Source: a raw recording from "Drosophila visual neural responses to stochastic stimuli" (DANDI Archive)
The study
The authors image neurons of the motion-detection circuit in the optic lobe of living fruit flies viewing visual stimuli. They alter ion channel expression in single cell types to ask how the timing of excitatory and inhibitory inputs sets the speed tuning of the direction-selective cells T4 and T5.

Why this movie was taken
It is one of many recordings of cell-type responses, here a female control fly with no manipulation listed (Mi4_GC6f); other flies carry cacophony RNAi in Mi4. Mi4 neurons, inhibitory medulla inputs to T4, express GCaMP6f (brighter when calcium rises). One two-photon fluorescence panel, 930 nm excitation. The clip is an excerpt (raw frames 4985-5764 of 11369), four raw frames averaged per movie frame, about 0.31 s apart, 0 to 59.69 s, assuming 13 Hz (a header says 3 Hz, taken as an error). Stored frames appear already motion-corrected, so jumps or black margins may remain; 1 px smoothing, fixed contrast, enlarged 2x. Scale, orientation and stimulus times are not recorded. Horizontal stripes or uniform flicker are probably stray stimulus light. The clip was not chosen for its content and may be uneventful.

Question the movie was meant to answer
How does calcium in Mi4 neurons of a control fly vary over time during a visual stimulation session, if at all, and where?

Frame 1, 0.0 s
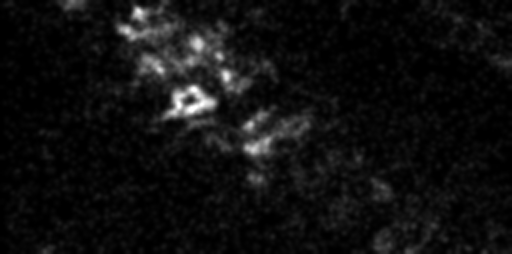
Mi4 neurons are columnar cells of the fly's medulla, roughly one per point in visual space. In other work, each has arbors in the distal layers, where it receives lamina and medulla input (notably from L5), and a terminal in layer M10, where it releases GABA onto T4 dendrites. Mi4 depolarises to brightening with a slow, sustained response. Its inhibition reaches T4 on one side of the dendrite, offset from the faster excitation by Mi1 and Tm3, so its timing helps determine which direction and speed T4 prefers. Voltage-gated channels such as cacophony, the Cav2-type calcium channel, admit calcium during depolarisation, and GCaMP6f reports that rise. This control fly shows Mi4 timing with its channels presumably intact.

At this moment the Mi4 neurites carry patchy GCaMP6f signal: bright varicosity-like spots and short processes form a band of clusters, probably arbors of several neighbouring columns cut by the optical plane. The strongest structure is a closed ring with tapering extensions, perhaps a looped arbor, or less likely cytoplasm around an unlabelled nucleus. Its brightness could mean high calcium or simply more indicator and membrane in focus; one frame cannot separate these, so this serves only as a reference for later changes.

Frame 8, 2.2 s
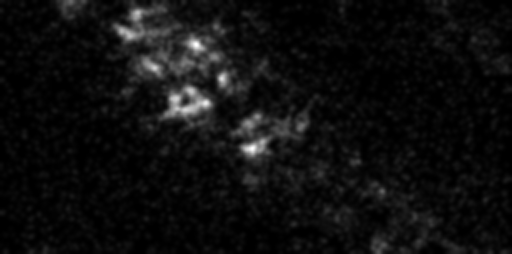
The ring-shaped Mi4 arbor and the bouton-like spot beside it lose signal together within the first 1.2 s and stay lower to 2.2 s, by roughly 15 and 25 percent. The ring flickers up at 1.8 s without regaining its first level. The fall is larger than the frame-to-frame variation, and it is local: the spot above the ring and the lower cluster stay close to where they began. If it is calcium, these two arbors, perhaps parts of one column, may have lost input as a bright feature left their part of the visual field. Faint processes beneath the ring fade within the first 0.3 s, and the ring's outline shifts, so small focal movement is a likely contributor.

In other work Mi4 signals with graded potentials, and its calcium responses to light last hundreds of milliseconds, so a strong one should span several frames here. No arbor shows such a rise, which could mean that these columns saw no effective brightening, or that rapid stochastic fluctuations largely averaged out. The ring repeatedly resolves into beaded segments, which favours looped neurites over a cell body, though not decisively.

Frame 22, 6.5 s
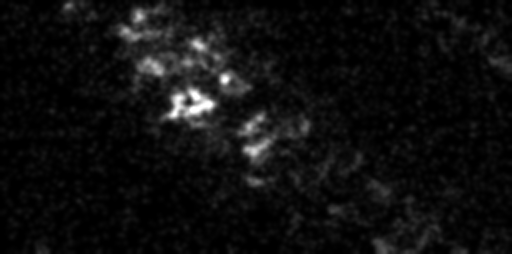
The ring-shaped Mi4 arbor gains signal, by about a quarter from 2.5 to 6.5 s, while more distant arbors lose it. Its segments brighten unevenly from 2.8 s, slip back around 5.5 s and are brightest at 6.5 s. The bouton-like spot beside the ring rises with it more weakly, mainly by 3.1 s. The spot just above dims from about 4.9 s, by roughly a third, and the processes at the near end of the band fade over the same second; the lower cluster weakens early and never regains its 2.2 s peak. These opposite courses argue against stray light or a circuit-wide change.

If it is calcium, the ring's column probably received brightening that its neighbours did not, depolarising the neurite and opening voltage-gated calcium channels. GCaMP6f decays within hundreds of milliseconds, so a rise over seconds would need sustained or repeated calcium entry.

Focal drift remains a serious alternative: faint processes appear at the far edge by 5.8 to 6.5 s as the blob at the opposite end of the band shrinks, and the ring's segments sharpen. A later fall with unchanged shape would favour calcium.

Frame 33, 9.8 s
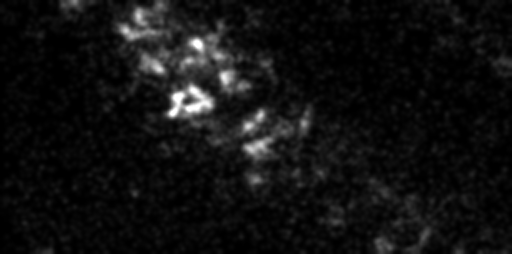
Mi4 arbors across most of the band gain signal together between 9.2 and 9.8 s, after a shared low. The ring-shaped arbor stays bright to 7.7 s, falls by about 15 to 20 percent over the next 1.5 s and rises by about 30 percent within 0.6 s at the end. The bouton-like arbor, the spot above the ring, the rod of the lower cluster and the arbors at the end of the band, which had dimmed most, rise in the same two frames. The ring's loop survives the dip, which fits falling and rising calcium, but its tapering limb lengthens and shortens between frames, so focal movement still contributes.

The arbors did not reach the low together: the lower cluster peaks around 7.7 s and then fades, while the spot above the ring has been weak since about 5 s. The shared low and recovery could reflect a wide-field darkening followed by brightening, which would first reduce and then restore the depolarisation of these ON cells and their calcium entry, at a speed GCaMP6f can follow. A brief axial shift of the tissue would look much the same, and without stimulus times this cannot be called a visual response.

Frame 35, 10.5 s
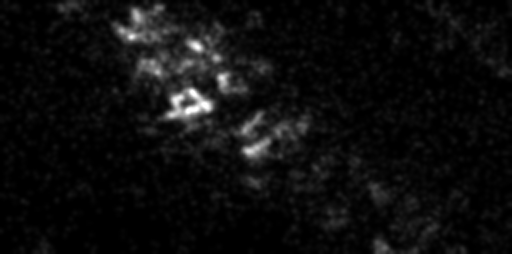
The ring-shaped Mi4 arbor holds the signal it regained, staying bright in every segment from 9.8 to 10.5 s, so its recovery from the 9.2 s dip was more than a one-frame fluctuation. If that signal is calcium, entry is roughly balancing extrusion and buffering, as would be expected of a graded neuron held at a steady depolarisation.

Its neighbours show no shared rise. The bouton-like arbor beside the ring and the small spot beyond the lower cluster weaken somewhat, while the lower cluster itself changes little in brightness. Several arbors change form instead: two beads above the lower cluster become one thin rod, the bouton-like spot opens into an angular process, and the ring's tapering limb lengthens. Neurites are unlikely to remodel this way within 0.7 s, so the optical plane has probably moved slightly through fixed branches. That strengthens the focal explanation for the small dimming here, and perhaps for part of the earlier shared dip.

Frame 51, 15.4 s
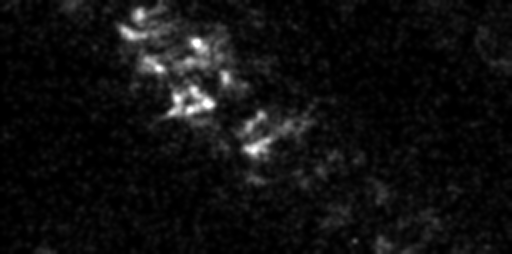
The ring-shaped Mi4 arbor steps down to a lower level that it then keeps, so the high signal of 10.5 s lasted only about two seconds. The ring stays bright to about 11.7 s, then loses roughly 15 percent by 12.6 s and flickers around that level to 15.4 s, with no lasting recovery. The bouton-like arbor beside it and the spot above it are also high to about 11.5 s and fall over the same period. The ring's loop and limb persist throughout, which fits falling calcium in these neurites more than it fits their leaving focus. Depolarisation of a graded neuron that wanes as local brightness falls would do this.

The other arbors follow their own courses. The end of the band is bright near 12.5 s, when the ring has already weakened, and the lower cluster is lowest at 14.2 to 14.8 s. By 15.4 s the cluster and the spot above the ring have brightened, but the ring only slightly, which argues against stray light or a uniform excitation change. Columns seeing different local brightness could behave this way, each Mi4 cell's calcium entry following its own input. The ring also becomes more beaded at 15.4 s, so a small focal shift may contribute.

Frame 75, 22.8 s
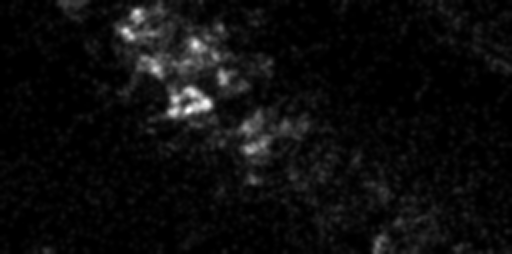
Mi4 arbors lose and regain signal at different times along the band. The arbors at the end beyond the ring fade first, by about a third at 16.6 to 17.2 s, and recover within a second. The ring-shaped arbor is also somewhat low then, climbs slowly to a modest peak at 20.3 s and falls back by 22.8 s. The bouton-like arbor beside the ring follows the same rise and fall more strongly, and the spot above the ring stays high to about 21 s and then loses about 30 percent by 22.5 s. If the signal is calcium, a slow rise and fall over seconds would suit a graded cell whose depolarisation tracks a changing local input.

The lower cluster does not follow the ring: it is brightest at 15.7 s, low for most of 17.8 to 20.6 s, and partly recovers before dimming again at 22.8 s. The arbor on the ring's other flank stays bright as the ring, bouton and spot decline. These separate courses argue against stray light or altered excitation, which should affect all arbors. However, the ring's tapering limb shortens and the bouton blurs at 22.8 s, so a slight focal shift may contribute.

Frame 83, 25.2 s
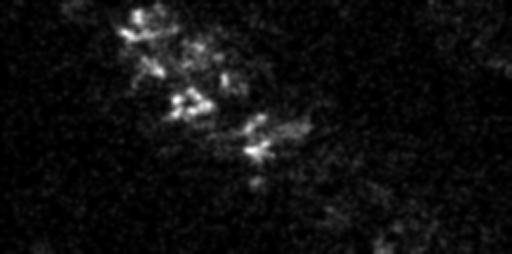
The ring-shaped Mi4 arbor sits at a low level, roughly 15 percent below its signal at 20 to 21 s, and the bouton-like arbor and the spot above the ring are low with it. The arbor on the ring's other flank stays bright, so not all of this part of the band has lost focus or excitation. Weak input to the ring's column, leaving the neurite less depolarised, would explain the low signal if it reports calcium.

The lower cluster makes the clearer change. It brightens by 23.1 to 23.4 s, is weak at 24.3 s and then gains about half again by 25.2 s, its body, rod and branched process rising together with the small spot beyond them. The arbors at the opposite end of the band brighten at the same time, while the spot above the ring fades. Several branches of one cluster rising in step would suit depolarisation of a single column, perhaps by local brightening.

Between 24.9 and 25.2 s, however, the cluster resolves into a rod and a branched process and faint neurites appear between it and the ring, so a small movement of the optical plane through fixed branches may add to the gain.

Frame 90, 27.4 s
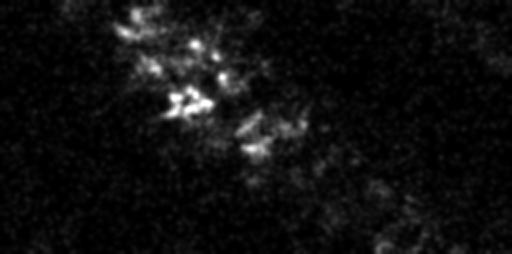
The ring-shaped Mi4 arbor probably gains calcium late in this interval. It changes little until 26.5 s, then strengthens by about a quarter over a second to 27.4 s, its segments brightening together while the loop keeps its shape. The bouton-like arbor beside it rises over the same frames, so the two may belong to one column. That fits a modest depolarisation spreading through a small arbor and adding calcium entry faster than it is cleared; the slow build-up is compatible with the sustained responses known for Mi4.

The lower cluster goes the other way. Its body, rod and branched process hold the gain that began by 25.2 s until about 26.5 s, then weaken from 26.8 s along with the small spot beyond them. A rise held for more than a second and then lost would suit a sustained depolarisation of that column ending as the ring's begins. The spot above the ring weakens around 26.2 to 26.8 s and only partly joins the rise. Opposite changes argue against stray light and could reflect different local input to different columns. A slight tilt of the tissue could also bring one group into focus as the other leaves; the lower cluster's rod thins as it dims.

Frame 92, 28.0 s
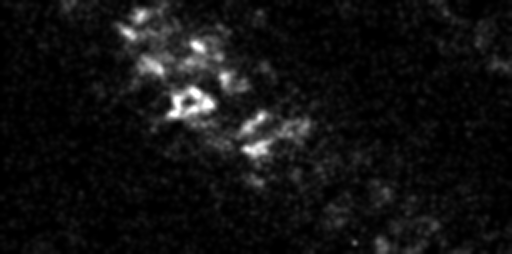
Most Mi4 arbors gain signal together by 28.0 s, one of the strongest shared rises so far. The ring-shaped arbor holds the gain of 27.4 s and adds a little, while the lower cluster reverses its recent weakening, its rod and branched process rising by more than a third between 27.7 and 28.0 s. The arbor on the ring's other flank brightens by nearly half in the same frame, and the spot above the ring and the bouton-like arbor recover from a one-frame dip. The processes at the end of the band stay weak, so this is not a uniform change of excitation. Brightening across several neighbouring columns could do this, each graded ON cell admitting calcium as it depolarises.

The ring's continued signal means that, if this is calcium, entry persisted through these 0.6 s, because GCaMP6f would probably have begun to dim noticeably had entry stopped.

Form changes too. The rod ends in a distinct bead, the bead near the spot above the ring fades, and the ring's segments join into a more continuous loop. A slight focal shift through fixed neurites could therefore add to a rise that so far rests on one frame in the lower cluster and flank.

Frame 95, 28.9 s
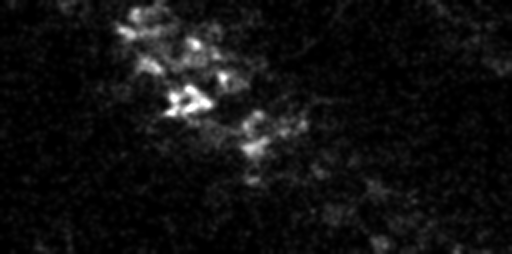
The ring-shaped Mi4 arbor still holds the signal it gained by 27.4 s, now for about 1.5 s. If this is calcium, continued entry is needed, and the sustained depolarisation known for Mi4 could provide it. The segments are near the display ceiling, however, so a modest rise or fall could go unseen.

The lower cluster loses signal again, so its recovery at 28.0 s was brief. Its rod and the branched process beside it weaken progressively from 28.3 s, and the body of the cluster is dimmer by 28.9 s. A fall over 0.6 to 0.9 s is a plausible pace for GCaMP6f once calcium entry declines, and that column's input may have dropped while the ring's did not.

Yet the rod also becomes a curved pair of beads, the small spot beyond the cluster strengthens, and hair-thin processes appear outside the band at 28.9 s. Fixed neurites entering and leaving the optical plane explain this combination at least as well.

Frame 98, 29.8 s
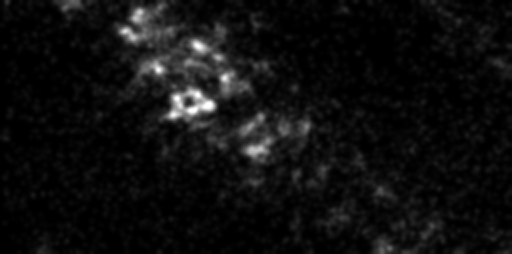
The ring-shaped Mi4 arbor begins to lose the signal it gained by 27.4 s, falling by about 10 percent from its level at 28.3 to 28.9 s, though it is still bright. If the signal is calcium, entry has started to drop below removal after about two seconds of near-balance, as depolarisation of the graded cell wanes. The arbor on the ring's other flank dims more, mostly at 29.8 s, which makes a fading local input plausible. By 29.8 s the ring's segments have separated into beads around a rounder opening, so a small focal change may contribute.

The lower cluster continues to weaken, and the small spot beyond it fades from 29.2 s, so calcium may still be falling in that column. However, the cluster's paired beads become a rod at 29.2 s, beads again at 29.5 s and a rod again at 29.8 s. Neurites cannot remodel back and forth in 0.3 s steps, so the tissue is probably jittering between nearby optical planes. This makes the dimming at 28.9 s, when the rod first became beads, less convincing as a calcium fall.

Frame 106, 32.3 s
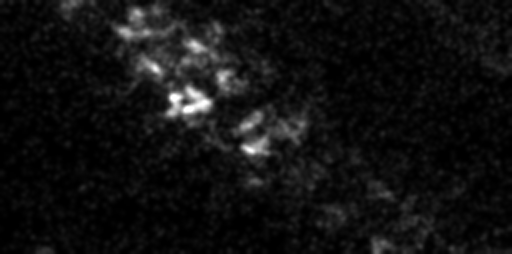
The ring-shaped Mi4 arbor finishes losing the gain it made at 27 s: by 30.5 to 31.1 s it is back near its level at 26 s, so the whole rise and fall lasted about three to four seconds with the loop preserved. That course would suit a sustained depolarisation of this graded cell that ended, with calcium then cleared. By 31.7 to 32.3 s the ring has regained some signal, mainly along the side facing away from the spot above it. That uneven recovery, with the loop's opening narrowing, points partly to a slight focal shift, since calcium would probably spread through so small a neurite.

The lower cluster shows a brief, coordinated gain as the ring is low, a modest candidate for local calcium entry. Its rod and body are weak at 30.2 s, stronger by 30.8 to 31.1 s and faded again by 32.0 s. The small spot beyond it follows, peaking at 31.1 s. A rise and fall over about a second suits GCaMP6f following a short depolarisation, perhaps by local brightening. The body's partial recovery at 32.3 s, without the spot, shows how close this is to the usual fluctuation.

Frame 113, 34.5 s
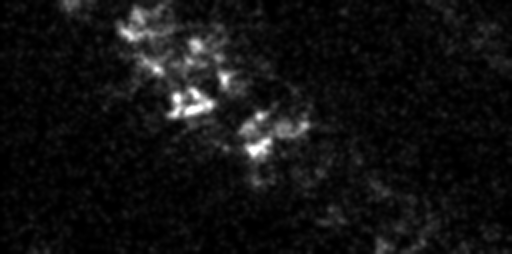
The lower Mi4 cluster makes its largest gain so far. Its body weakens around 32.9 to 33.2 s and is then high from 33.5 to 34.5 s, while the branched process beside it rises to roughly half again its level at 32 s and peaks at 33.5 s; the rod and the small spot beyond rise with them. Several branches of one cluster rising within 0.3 s and staying high for a second suit depolarisation of that column, perhaps by brightening, with calcium entry running ahead of removal.

The gain spreads along the band. The arbor on the ring's other flank brightens from 33.5 s, the bouton-like arbor from 33.8 s and the arbors at the end of the band by 34.2 s. The ring-shaped arbor is bright at 32.6 s, weaker to 33.5 s and bright again by 34.2 s, while the spot above it hardly changes. A brightening that reached several columns could do this.

Form changes as well at 34.5 s: the rod splits into a bead and a diffuse patch, the small spot beyond it spreads and fades, and the bouton turns from compact to angular. Fixed neurites moving through the optical plane may therefore add to the last frame, but they explain the sustained gain less well.

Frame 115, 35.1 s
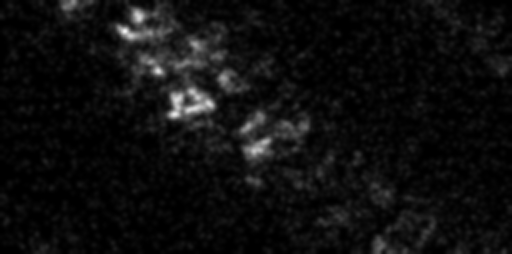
Most Mi4 arbors start to lose signal together, a probable fall in calcium. The spot above the ring falls most, by more than a third between 34.8 and 35.1 s, and the lower cluster's body, rod and branched process lose about a third in the same step, so the gain seen from 33.5 s has ended. The bouton-like arbor beside the ring fades over the full 0.6 s, and the ring itself dims by about a fifth, mostly in the last frame, with its loop intact. If these columns lost bright input together, reduced depolarisation would admit less calcium, and GCaMP6f can begin to fall this quickly.

The decline is not shared by all arbors: at the end of the band beyond the ring, one bead holds its brightness, which argues against a uniform excitation change. Form shifts too. The bouton opens into a small faint ring, the lower cluster's bead and patch rejoin as a rod, and a faint looped outline appears at the band's opposite end. A slight tilt or axial shift through fixed neurites therefore remains a real alternative.

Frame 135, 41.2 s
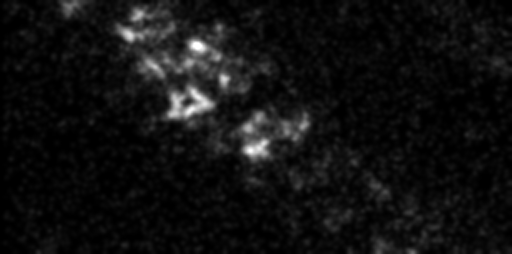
The whole Mi4 band drops to its lowest signal so far and then recovers at different speeds. At 35.4 s the arbors average about half their level a second earlier: the ring-shaped arbor has lost more than a third, the bouton-like arbor and the spot above the ring more than half, and now the arbors at the end of the band have fallen too. The layout and the ring's loop are preserved, no new structure enters, and the dark background does not change, so a shared fall in calcium is the better reading. A wide-field darkening would do this by removing depolarisation from these ON cells; a brain-state change is another possibility, and an axial shift is not excluded.

Recovery differs between columns. The lower cluster is largely back by about 36.3 s and the ring by 37 s, the end of the band by 37.8 s, and the spot above the ring only by 38.2 s. Cells regaining their input at different times would look like this. The spot condenses from a diffuse patch as it returns, so focus may contribute there, and it then stays fairly bright to 41.2 s. The ring and bouton weaken again around 40 to 41 s while the spot holds.

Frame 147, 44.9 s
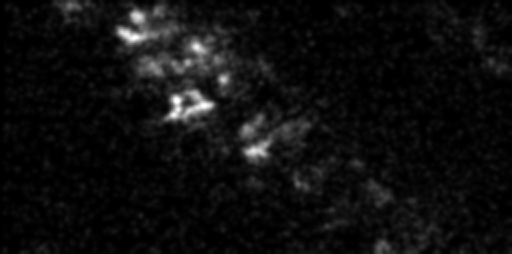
The lower Mi4 cluster gains signal briefly and then loses it across all its branches together. Body, rod and branched process are high from 41.5 to 42.2 s and then fall by roughly a quarter to a third by about 43 s, after which the body flickers around that level and the branch fades a little more by 44.9 s. A rise held for under a second and lost over about one second would suit a short depolarisation of this graded neuron, with calcium entry falling below removal. The branched process also becomes a smooth, diffuse streak, so part of it may simply have left the optical plane.

The spot above the ring does not share this fall: it flickers around a steady level from 42.2 s, after a high at 41.2 to 41.5 s. The ring-shaped arbor dips only slightly around 43.1 s and returns to its level, while the arbors at the far end of the band beyond it become brighter, mainly by 44.0 s. This argues against a uniform excitation change, but local differences in calcium and a slight tilt of the tissue remain hard to separate.

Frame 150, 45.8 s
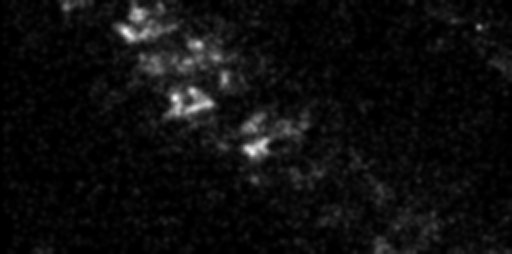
The ring-shaped Mi4 arbor and its close neighbours lose signal together. By 45.8 s the ring is down by nearly a fifth from 44.9 s, after a partial one-frame recovery at 45.5 s, and the bouton-like arbor beside it and the arbor on its other flank decline over the same period. The spot above the ring falls by about a third between 45.2 and 45.5 s and stays low. Four neighbouring arbors falling within 0.9 s are a better candidate for a drop in calcium than one would be, as if this part of the visual field had darkened and these ON cells had become less depolarised.

The lower cluster's body does the opposite, strengthening slightly to 45.8 s, and the arbors at the end of the band stay bright. These unequal courses argue against a uniform excitation change, but they do not establish a visual response. The flank arbor and the bead beside the spot blur as they dim, and the ring's corners round off and sharpen again, so slight movement of fixed neurites through the optical plane may explain part of the loss.

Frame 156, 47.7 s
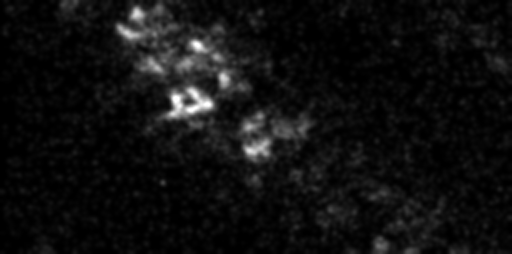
The ring-shaped Mi4 arbor and its neighbours probably gain calcium together over about a second, one of the better candidates for a shared response. The ring is weakest at 46.2 s, strengthens through 46.8 s, and is bright in nearly all its segments from 47.1 to 47.7 s with its loop preserved. The spot above the ring and the bouton-like arbor beside it recover over the same period, and the arbor on the ring's other flank partly does, so the shared fall at 45.2 to 45.8 s was not a lasting decline. A gradual rise that then holds fits sustained depolarisation of these graded ON cells, perhaps by brightening across adjacent columns, with calcium entry briefly exceeding removal.

The end of the band also brightens, by 47.1 s. The lower cluster gains briefly but does not hold it: its body is bright at 46.8 to 47.4 s, then dims and splits into two lobes at 47.7 s. The bouton-like arbor also briefly opens into a small loop at 46.8 s, so a slight focal tilt through fixed neurites could still contribute.

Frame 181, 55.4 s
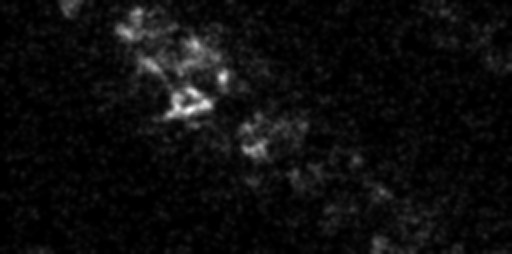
Mi4 arbors lose the gain of 47.7 s, and several then reach a shared low at 55.4 s. The ring-shaped arbor is still bright at 48.9 s, falls by about 13 percent by 50.2 s and stays near that level to about 54 s, with its loop intact. The bouton-like arbor beside it declines too, less steadily. That would suit depolarisation waning over a second or two, with calcium entry settling at a lower balance with removal.

The lower cluster has its own brief event: its body is strongest at 49.5 s, about a third above its earlier level, and falls back within a second. The spot above the ring stays fairly bright to 54.8 s.

By 55.4 s the lower cluster, the spot above the ring and the arbors at the end of the band are all dim, while the ring and the bouton-like arbor keep their signal. Calcium could fall in some columns only, if those lost bright input. However, the spot becomes a diffuse patch, and a thin process linking the flanking arbor to the ring becomes clear at 55.4 s, so a focal tilt probably explains part of this last change. The apparent link favours a looped neurite over a cell body.

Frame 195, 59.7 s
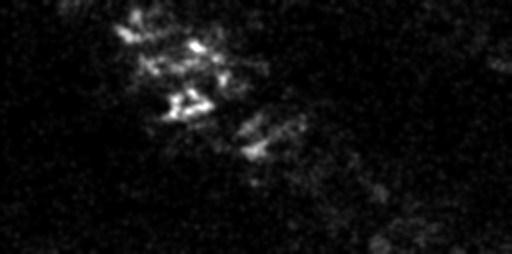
The spot above the ring-shaped Mi4 arbor probably regains calcium over several seconds. A dim, diffuse patch at 55.4 s, it is compact by 56.9 s and brightest at 59.1 to 59.7 s. A rise this slow would suit renewed, sustained depolarisation, with calcium entry outpacing removal, though its change from patch to bead also fits return to focus.

The lower cluster follows a shorter course: it strengthens to 56.9 to 57.5 s, drops by 58.2 s and only partly recovers, so its column may have received a separate, briefer input. The ring is modestly brighter from 56.0 s and keeps its loop. The thin process joining it to the flanking arbor is gone by 56.0 s, so that link was weaker evidence for a looped neurite than I suggested.

Over the minute, Mi4 signal mostly varied locally, with one fall shared by the whole band at 35.4 s, but without stimulus times or a stable focal plane no change can be called a visual response.

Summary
Mi4 neurons depolarise to brightening, in other work slowly and in graded fashion. Voltage-gated channels admit calcium, and their GABA release shapes the direction and speed tuning of T4. Here GCaMP6f marked a band of arbors, probably from neighbouring columns, that kept the same layout from 0.0 to 59.7 s.

The largest event was a fall shared by the whole band: from 34.2 to 35.4 s the arbors dropped to about half their level, then recovered over one to three seconds, the lower cluster and ring first and the spot above the ring last. It followed a period of high signal, with a shared peak at 28.0 to 28.6 s and a strong lower-cluster gain at 33.5 to 34.5 s. Smaller changes came and went. Most arbors rose together from 9.2 to 9.8 s. The ring and the bouton-like arbor beside it stepped down near 12 s, rose by about a quarter from 26.5 to 27.4 s and lost that gain by 30.5 s. Ring, bouton and spot fell by 45.8 s and recovered by 47.7 s. The lower cluster had its own peaks, as at 25.2 to 26.5 and 49.5 s. Some changes came with altered shape, so focal movement probably contributed.

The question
The movie answers this partly. Mi4 signal varied over one to several seconds, mostly within groups of neighbouring arbors and once across the whole band. The best candidates for calcium change are the fall at 35.4 s, with the layout preserved and nothing new entering focus, the ring and bouton's rise and fall at 26.5 to 30.5 s with the loop intact, the lower cluster's gains at 25 and 33.5 s, and the fall and rise at 45 to 48 s. A steady dark background and groups changing differently argue against stray light as the main cause. Focal shifts could explain part of these changes, and without stimulus times none can be called visual. Nor can one control recording show what cacophony contributes.

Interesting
First, nearly all arbors fell together at 35.4 s. Shared loss of bright input or a brain-state change could coordinate columns. I am fairly sure of the fall, but not its cause. Aligning traces to stimulus and behaviour, with recordings in darkness and a calcium-insensitive red label in Mi4 as a movement control, would separate these.

Second, the arbors fluctuated as groups: ring with bouton, the parts of the lower cluster, the spot above the ring with its neighbours, and the arbors at the end of the band. Within groups the traces were strongly correlated (about 0.75 to 0.9), between groups mostly weakly (below 0.5). Each group may be one column's Mi4 cell following its own local input. Confidence is moderate, because tissue tilt also moves neighbours together. Mapping each arbor's receptive field, with rapid volumetric imaging, would test it.

Third, the ring-shaped arbor stayed among the brightest structures all minute, even at 35.4 s. It could have high resting calcium, more indicator or simply more membrane in focus. I am fairly sure of the persistence, but not its cause. The red label would allow a ratio, and a z-stack would show whether it is a looped neurite or a cell body.

